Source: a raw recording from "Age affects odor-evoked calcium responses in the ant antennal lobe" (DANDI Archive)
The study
The authors image the antennal lobe of living clonal raider ants (Ooceraea biroi) during stimulation with five general odorants, two alarm pheromones or paraffin oil solvent. They ask whether odour coding differs between young, nurse-like ants (about two weeks old) and older, forager-like ants (about two months old).

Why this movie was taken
It is one of many recordings, a solvent control in a 20-day-old worker of the young group (clonal line B; ie1-DsRed, ObirOrco-QF2, 15xQUAS-GCaMP6s). GCaMP6s reports calcium in Orco-positive olfactory sensory axons in the glomeruli. Right antennal lobe, two-photon; up lateral, right anterior. Top row: mean of 4 planes, 25-70 µm deep; bottom: mean of 4 planes, 85-130 µm. Left: fluorescence, contrast set per row. Right: dF/F against the first 3 volumes (dark grey no change, brighter a rise, black a fall). 40 volumes, 1.21 s apart, 0-47.18 s; 0.385 µm per pixel. Paraffin oil triggered 2.4-7.4 s. Planes are aligned in x and y only: depth shifts can give flicker or bright and dark mottling, and bleaching slow dimming. Glomeruli outside these planes are missed.

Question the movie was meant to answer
Does the glomerular signal change when solvent alone is given, and if so where and when, and can any change be told apart from brain movement or bleaching?

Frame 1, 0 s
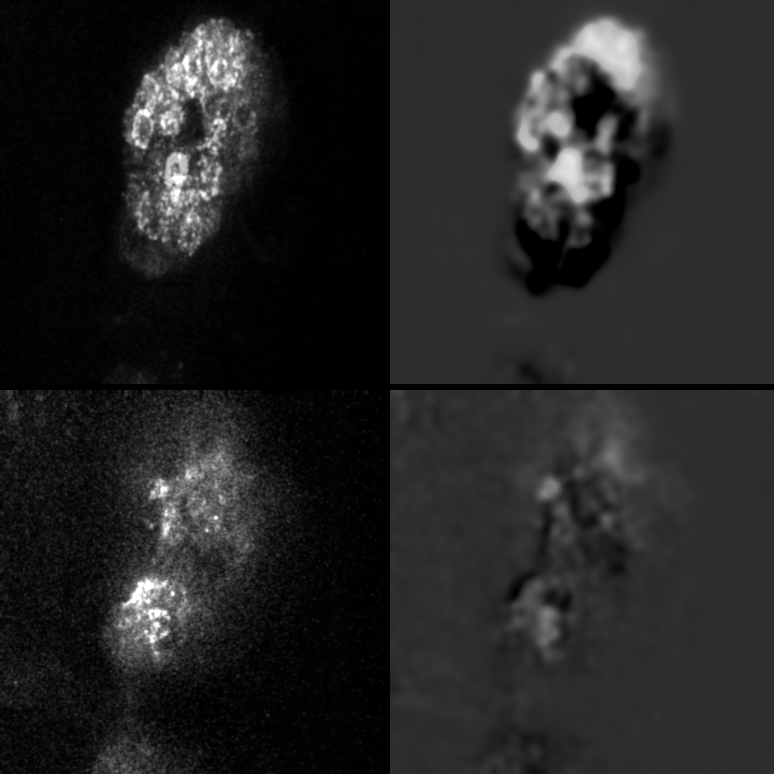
The antennal lobe is the ant's first olfactory relay. Sensory neurons in the antenna send their axons here, and in insects those sharing a receptor generally converge on the same glomerulus, where they synapse onto projection neurons and local interneurons. Odour binding to a receptor-Orco channel makes these neurons fire, and calcium entering their terminals brightens GCaMP6s; this movie therefore reads sensory input, not lobe output. Paraffin oil will test whether solvent, or the puff itself, drives any glomerulus.

No stimulus has arrived yet, so the fluorescence reflects resting calcium and the density of labelled axons. In the shallow planes, terminals pack into closely set glomeruli, several with bright rims and dimmer centres, as expected where sensory axons fill the outer shell. They surround an unlabelled core that probably carries other neurites. Deeper, labelled axons form a compact medial cluster and a fainter lateral group.

The dF/F is already strongly uneven: the shallow lateral end and, most of all, a bright glomerulus medial to the core read far above baseline (roughly +110% and +160%), while the core, the medial end and the anterior edge are low. Opposite changes spanning whole blocks of tissue suit a brain shifting or tilting during the three baseline volumes better than odour coding. Spontaneous firing could contribute, but this unstable baseline makes later changes harder to trust.

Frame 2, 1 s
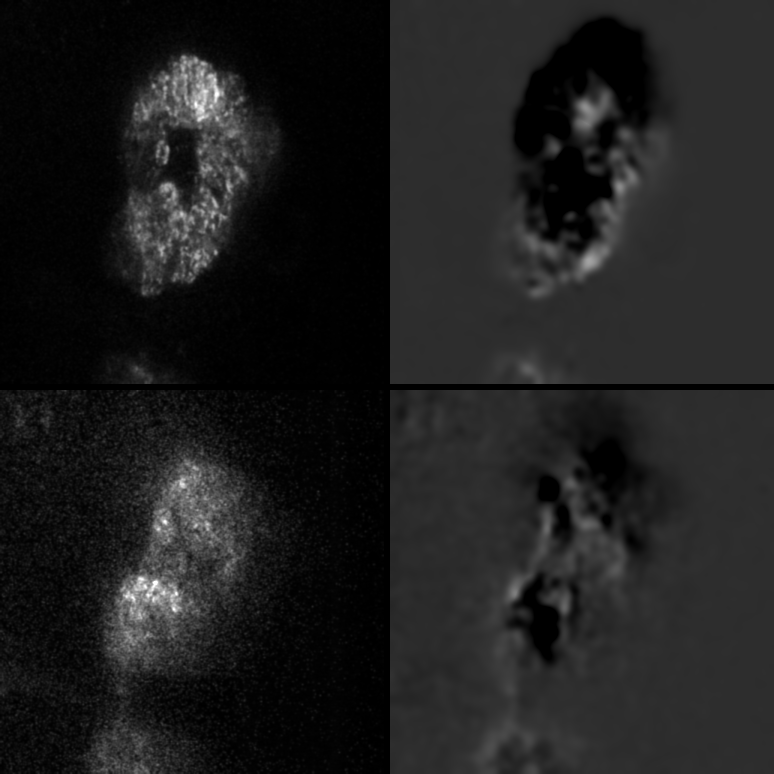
The brain has moved within the head before any paraffin oil has been delivered. In the shallow planes the lobe's tissue has slid medially by roughly 10 µm and is cut at a different level: the lateral tip has retreated, labelled terminals extend further medially, and the unlabelled core is larger. Several rimmed glomeruli that were distinct a second ago are gone, while the rounded one beside the core and the bright one medial to it are still recognisable, each carried medially with the core and reduced to a smaller, fainter ring. A calcium change could brighten or dim terminals, but it could not carry glomeruli and core together like this.

The dF/F has largely reversed: the lateral end falls while the medial and anterior margins rise. Deeper, the compact medial cluster also loses signal in its centre, so both depths are affected together. This strengthens the case for movement or tilt, probably from muscle contraction or haemolymph pumping, though neither is visible. Because both positions enter the three-volume baseline, some later rises and falls will reflect anatomy alone. Spontaneous sensory firing could be hidden underneath, but cannot be isolated here.

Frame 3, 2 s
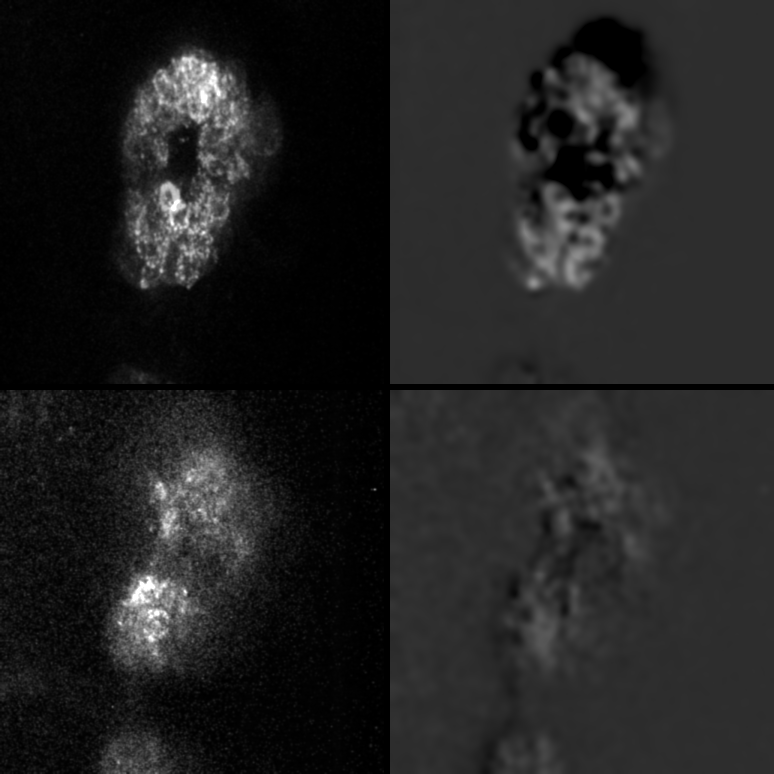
The lobe is only partly settling after its lurch. Its deeper tissue is nearly back where it was at 0 s, with the medial cluster's centre restored and dF/F close to baseline. Its shallow tissue is still displaced medially by roughly 10 µm, though cut at a different level from a second ago, so the movement is probably a tilt or rotation rather than a uniform slide.

In the shallow planes a sharply outlined, rimmed glomerulus stands on the medial side of the unlabelled core. Its place relative to the core marks it as the bright glomerulus seen medial to the core at 0 s, carried medially. The lateral tip stays low in dF/F, and across the medial half dF/F rises in linked rings. These probably trace axon-filled glomerular shells coming into focus, since they span many neighbouring glomeruli rather than a selected few.

The paraffin oil trigger falls at about this volume, but vapour still has to reach the antenna. A very early response cannot be excluded on timing alone, yet this volume also belongs to the baseline and nothing here separates calcium entry from movement.

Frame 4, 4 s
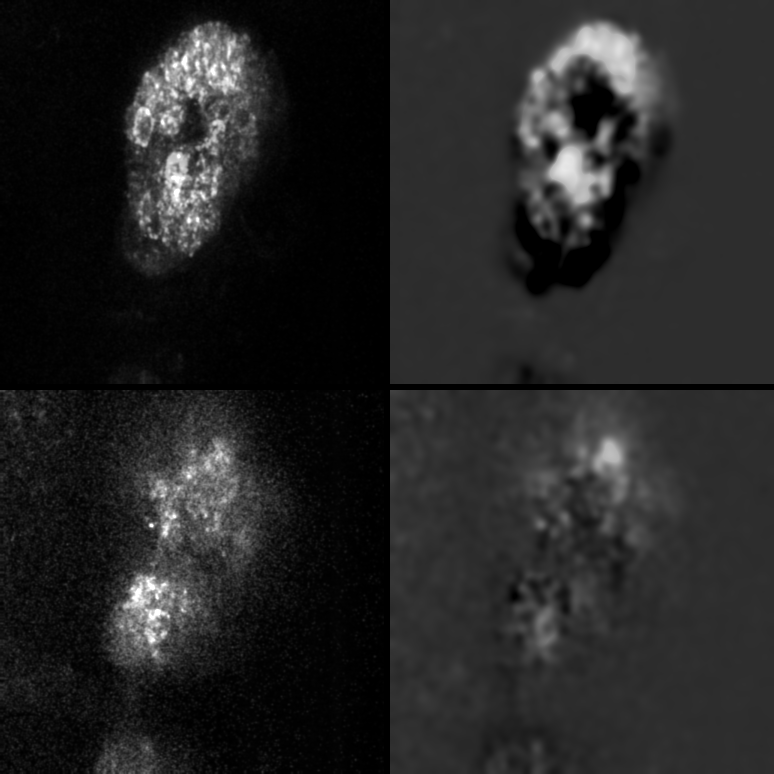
The antennal lobe has swung back to nearly the position it held at 0 s, completing the return that had barely begun in the shallow planes at 2 s. The lateral tip, the rimmed glomerulus on the posterior edge, the bright central glomerulus and the smaller, more lateral core are all back in their earlier places, and the medial end has dropped out of the shallow planes again. The deeper medial cluster, already restored at 2 s, stays almost in place.

The strong central and lateral dF/F rises are easily mistaken for an odour response, but both were already present at 0 s, before the trigger, at about the same strength. The central glomerulus now occupies tissue that was unlabelled core at 1 and 2 s, so two of the three baseline volumes are nearly dark there and unchanged tissue must read as a large rise. The medial loss is the mirror image.

The deep lateral tip is more ambiguous, because its rise clearly exceeds its 0 s level. Paraffin oil has now been triggered and a puff could provoke movement, but this excursion began before it. Sensory calcium entry cannot be excluded at the deep tip, though no shallow glomerulus shows a rise separable from the return of its anatomy.

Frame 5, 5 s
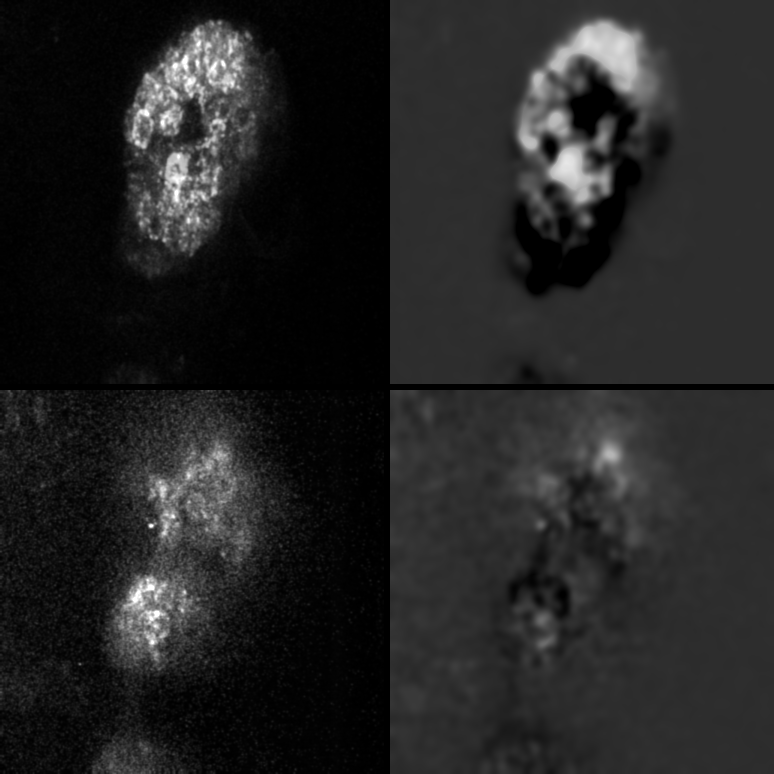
The lobe has come to rest, finishing its return to the 0 s position while paraffin oil is still being delivered. In the shallow planes the rimmed posterior glomerulus, the bright central glomerulus and the unlabelled core now match 0 s even more closely than at 4 s. The strong lateral and central dF/F rises persist at about their 0 s strength because the baseline averages one volume like this with two displaced ones. They need no calcium entry to explain them.

This stillness makes 0, 4 and 5 s comparable. The glomeruli around the posterior edge rise a little from 4 s, but only toward their 0 s brightness. The deeper tissue as a whole was about 6% above its 0 s level at 4 s and is back to it now, the medial cluster loses signal around its lateral rim, and the deep lateral tip weakens while staying above 0 s. Such small, mixed changes probably reflect the last of the settling, perhaps with residual depth drift. A very brief, weak deep response at 4 s could look similar, but no growing solvent response follows, and no glomerulus brightens clearly on its own.

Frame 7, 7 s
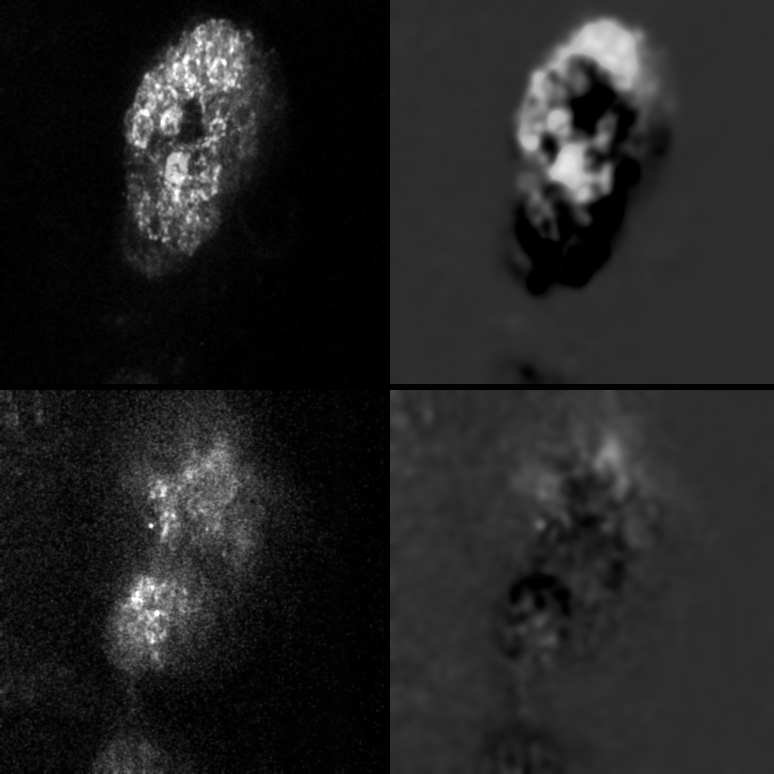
The antennal lobe holds nearly still through the rest of paraffin oil delivery, and its sensory terminals show no clear solvent response. The shallow outline, the unlabelled core and the rimmed glomeruli stay in place, and the large lateral and central dF/F rises neither build nor decay noticeably. They sit at about the level they had at 0 s, before the trigger, so they reflect the mixed baseline rather than a sustained response.

Small changes run in opposite directions. The rounded glomerulus just posterior to the core strengthens slightly and its rim sharpens, but this only restores its 0 s brightness, while a small patch medial to the central glomerulus fades. In the deeper planes, the medial cluster darkens further along its lateral rim, its small medial rise also weakens, and the deep lateral tip continues to fade. Slow residual tilt probably explains these together. Bleaching alone would not brighten one glomerulus while dimming others, and weak sensory input to the posterior glomerulus cannot be told from a focus change.

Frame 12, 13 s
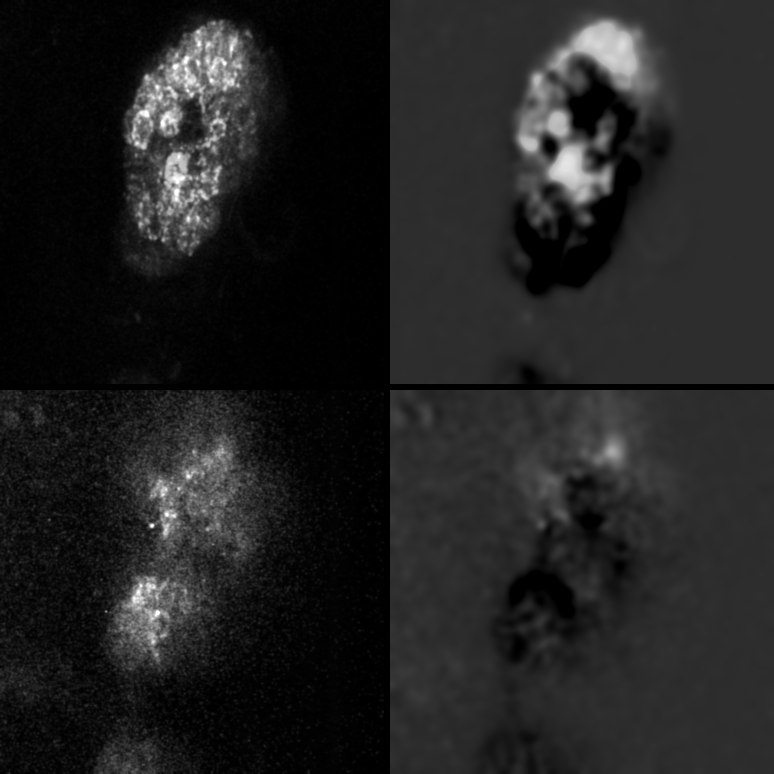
The antennal lobe stays near its original position after paraffin oil ends, and its sensory terminals show no clear off-response. In the shallow planes, the large lateral and central dF/F rises persist for nearly six seconds after the puff, just as they stood before it, which again marks them as a product of the mixed baseline. The rounded posterior glomerulus also stays near its 0 s brightness, so its small gain does not follow the stimulus either.

The deeper planes change more. The lateral crescent of the medial cluster stays low, then widens and darkens most in the last volume, when the cluster as a whole drops to about three-quarters of its 0 s signal, and patches of the lateral group also lose signal. A small further depth shift or tilt probably links these changes. Reduced firing or presynaptic inhibition could also lower terminal calcium, but neither can be isolated here. Bleaching alone would not be so patchy.

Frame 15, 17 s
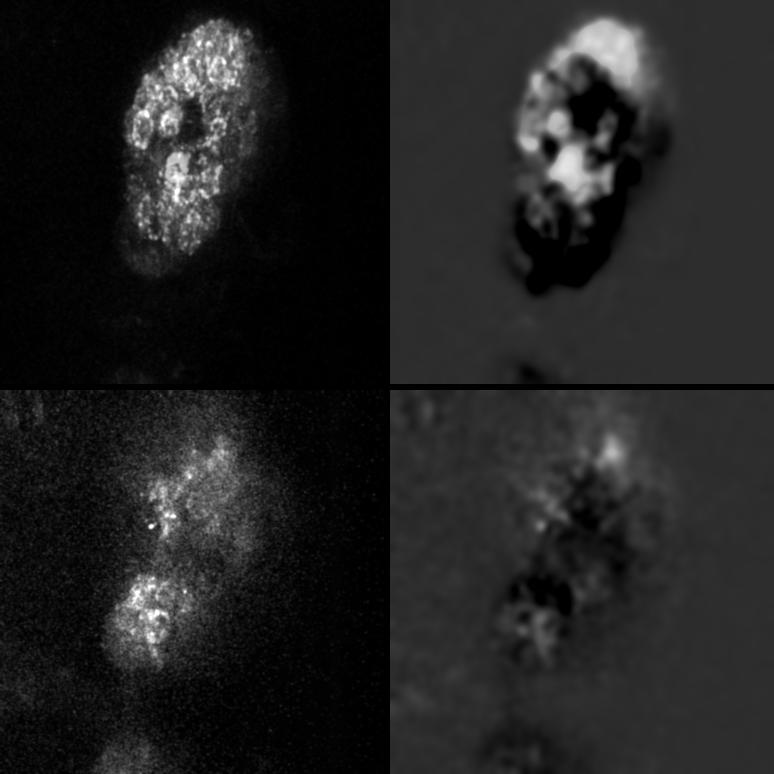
The antennal lobe remains close to its original position, and the deep medial cluster recovers from the dip at 13 s. Its centre and medial part return to baseline or slightly above by 15 s and stay there, while its lateral crescent remains low but breaks into patches by 17 s. The dip was therefore largely reversible outside the crescent, which argues against bleaching and against lasting suppression of the sensory terminals.

Fine axonal structure within this cluster also becomes more distinct as it brightens, so a small return in depth probably brings different terminals into focus. A renewed calcium rise from spontaneous firing is possible, because the shallow glomeruli barely change at the same time. A delayed solvent response is less likely, as the rise begins more than five seconds after the puff ended and mainly reverses a recent loss.

The large shallow lateral and central dF/F rises do not decay over these seconds, in keeping with a baseline fault rather than odour-driven calcium.

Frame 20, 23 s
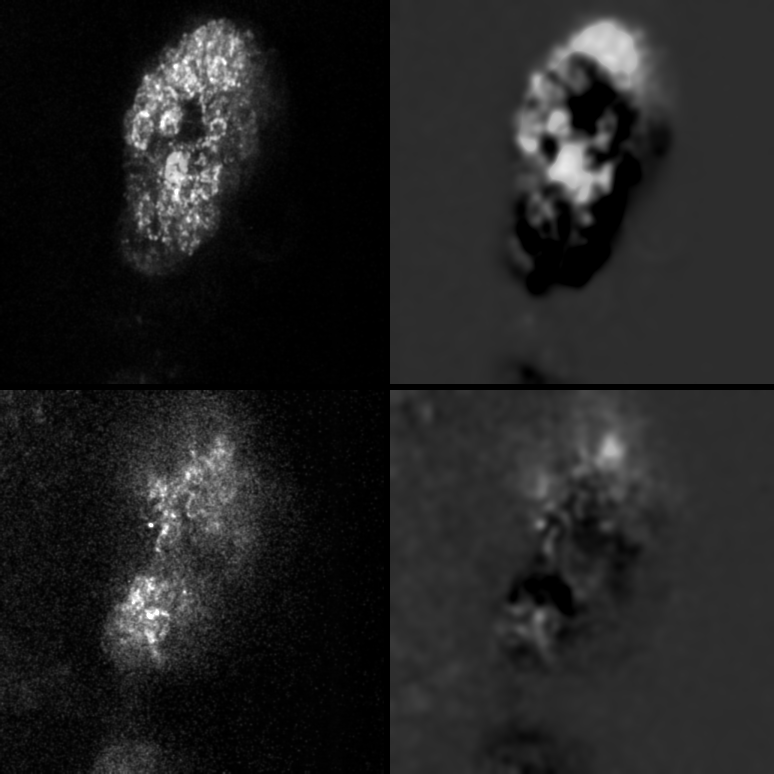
The antennal lobe is probably still drifting slightly in depth, and its sensory terminals show no delayed solvent response. The deeper planes change most. In the lateral group, the scattered terminals that stood out along the posterior side lose prominence, while a thin, winding axonal strand running toward the medial cluster becomes distinct at 22-23 s. Labelled processes swapping places within a group suit new tissue entering focus. Calcium entry could reveal a dim axon, but would not readily explain the neighbouring rearrangement.

In the medial cluster, the lateral crescent closes into a continuous low band by 21 s, so its break-up at 17 s was only a brief fluctuation, not the start of recovery. The rest of the cluster stays near or slightly above baseline, which argues against general suppression or bleaching.

The shallow glomeruli barely change and still match their 0 s layout. Their lateral and central dF/F rises persist almost 16 s after the puff because the baseline itself was displaced.

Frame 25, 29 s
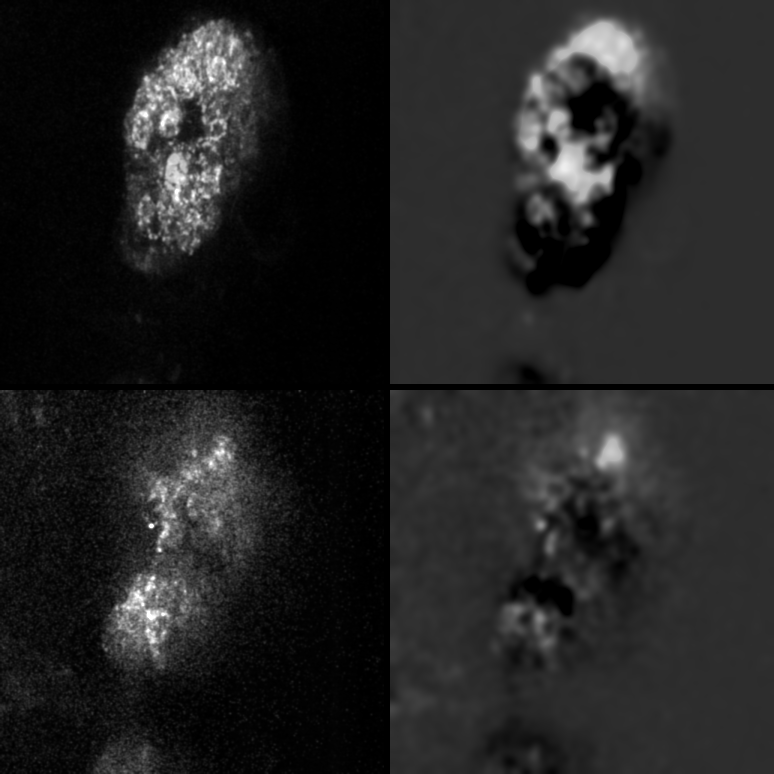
The antennal lobe still holds close to its original position, with slow local changes about 16-22 s after paraffin oil ended. In the shallow planes, a small glomerulus near the medial end, on the posterior side, gains a modest dF/F rise by 28-29 s, while the large lateral and central rises stay put.

In the deeper planes, the medial cluster brightens along its posterior side from about 27 s as the low lateral band thins. The lateral tip also ends brighter and more compact, but it dips at 27 s, so this is a fluctuating gain rather than a steady climb.

The new gains coincide at both depths and come with altered axonal detail, so slight tilt or depth drift probably causes them. Spontaneous sensory firing could add to them, but a solvent response this late is unlikely, and bleaching cannot produce a rise.

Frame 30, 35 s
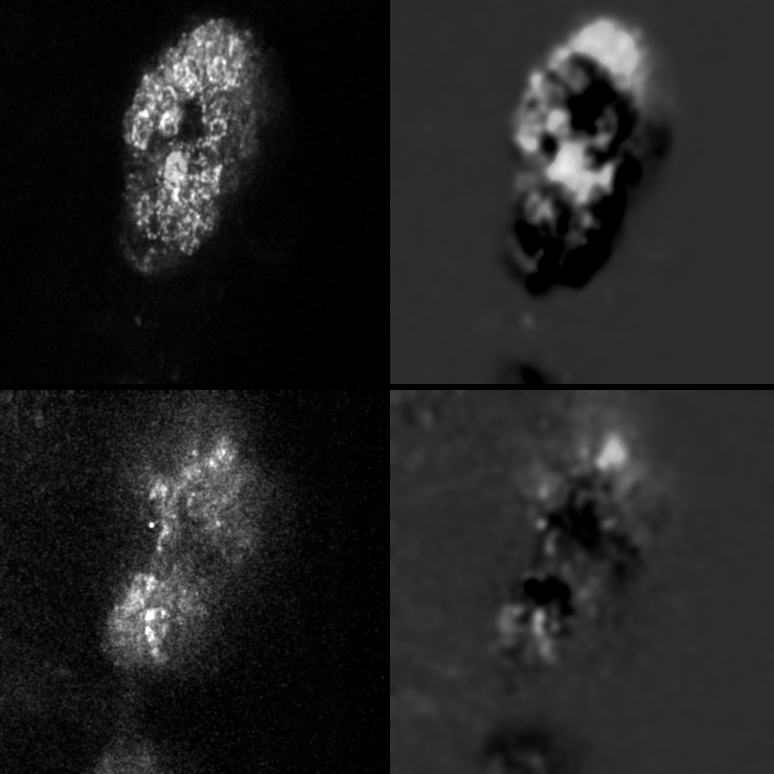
The antennal lobe probably keeps drifting slightly in depth, 22-28 s after paraffin oil ended, and its sensory terminals still show no solvent-linked response. In the deep medial cluster, a narrow axonal streak along the lateral-medial axis gains dF/F by 31 s, slips at 33 s, then becomes its clearest feature at 34-35 s. The branched axons around it lose detail, and the winding strand in the lateral group breaks into separate patches as the middle of that group darkens. These exchanges suit different axons entering focus. Spontaneous calcium entry could add to the streak, but bleaching could not brighten it.

The low lateral band narrows at 31 s but widens again from 33 s, so the thinning I noted at 29 s was not the start of a lasting recovery.

The large shallow rises persist. The small posterior glomerulus near the medial end fluctuates, slipping at 33 s and ending at or slightly above its 29 s level, so its gain is not fading; weak spontaneous input and focus change both remain possible.

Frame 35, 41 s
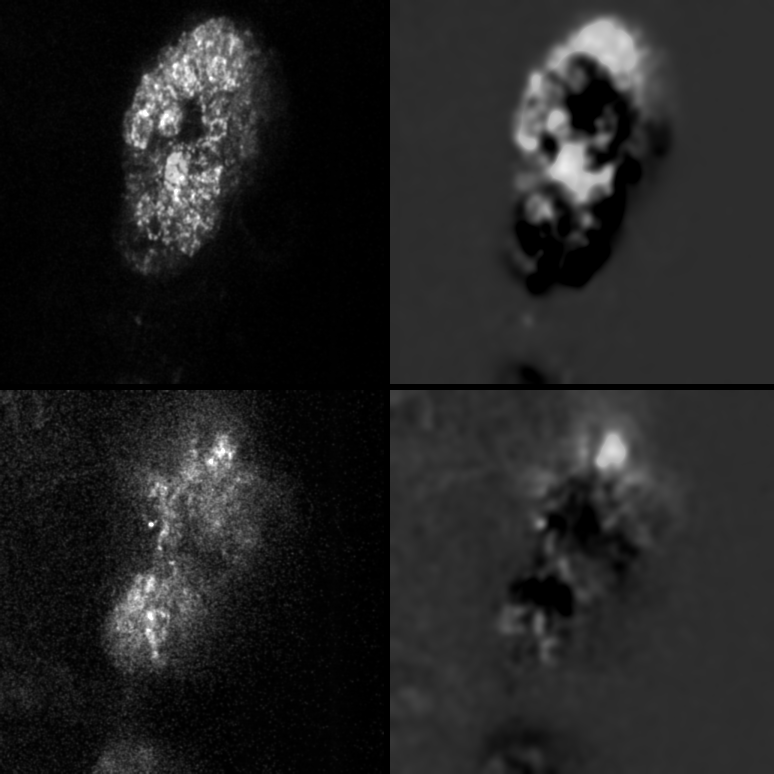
The antennal lobe is probably still shifting slightly in depth or tilt, 28-34 s after paraffin oil ended, and its sensory terminals show no solvent-linked response. In the deep medial cluster, the axonal streak stays distinct through 36 s, then weakens and breaks up by 40-41 s, while the low lateral band spreads posteriorly from about 39 s. Over the same period, axons at the deep lateral tip become brighter and more compact, reaching about twice their 0 s brightness. Opposite changes at the two ends suit a slight tilt; bleaching alone could dim the streak but could not brighten the tip. Spontaneous firing in different axons could also contribute.

In the shallow planes, the small posterior glomerulus near the medial end gains further, its dF/F rise becoming strongest at about 40 s. Weak spontaneous input there remains possible, though a focus change would look the same; a solvent response this late is unlikely. The central rise stays level, while the lateral rise has slipped slowly, from about +97% at 5 s to about +70%, a gradual decline that suits bleaching or drift rather than vapour clearing.

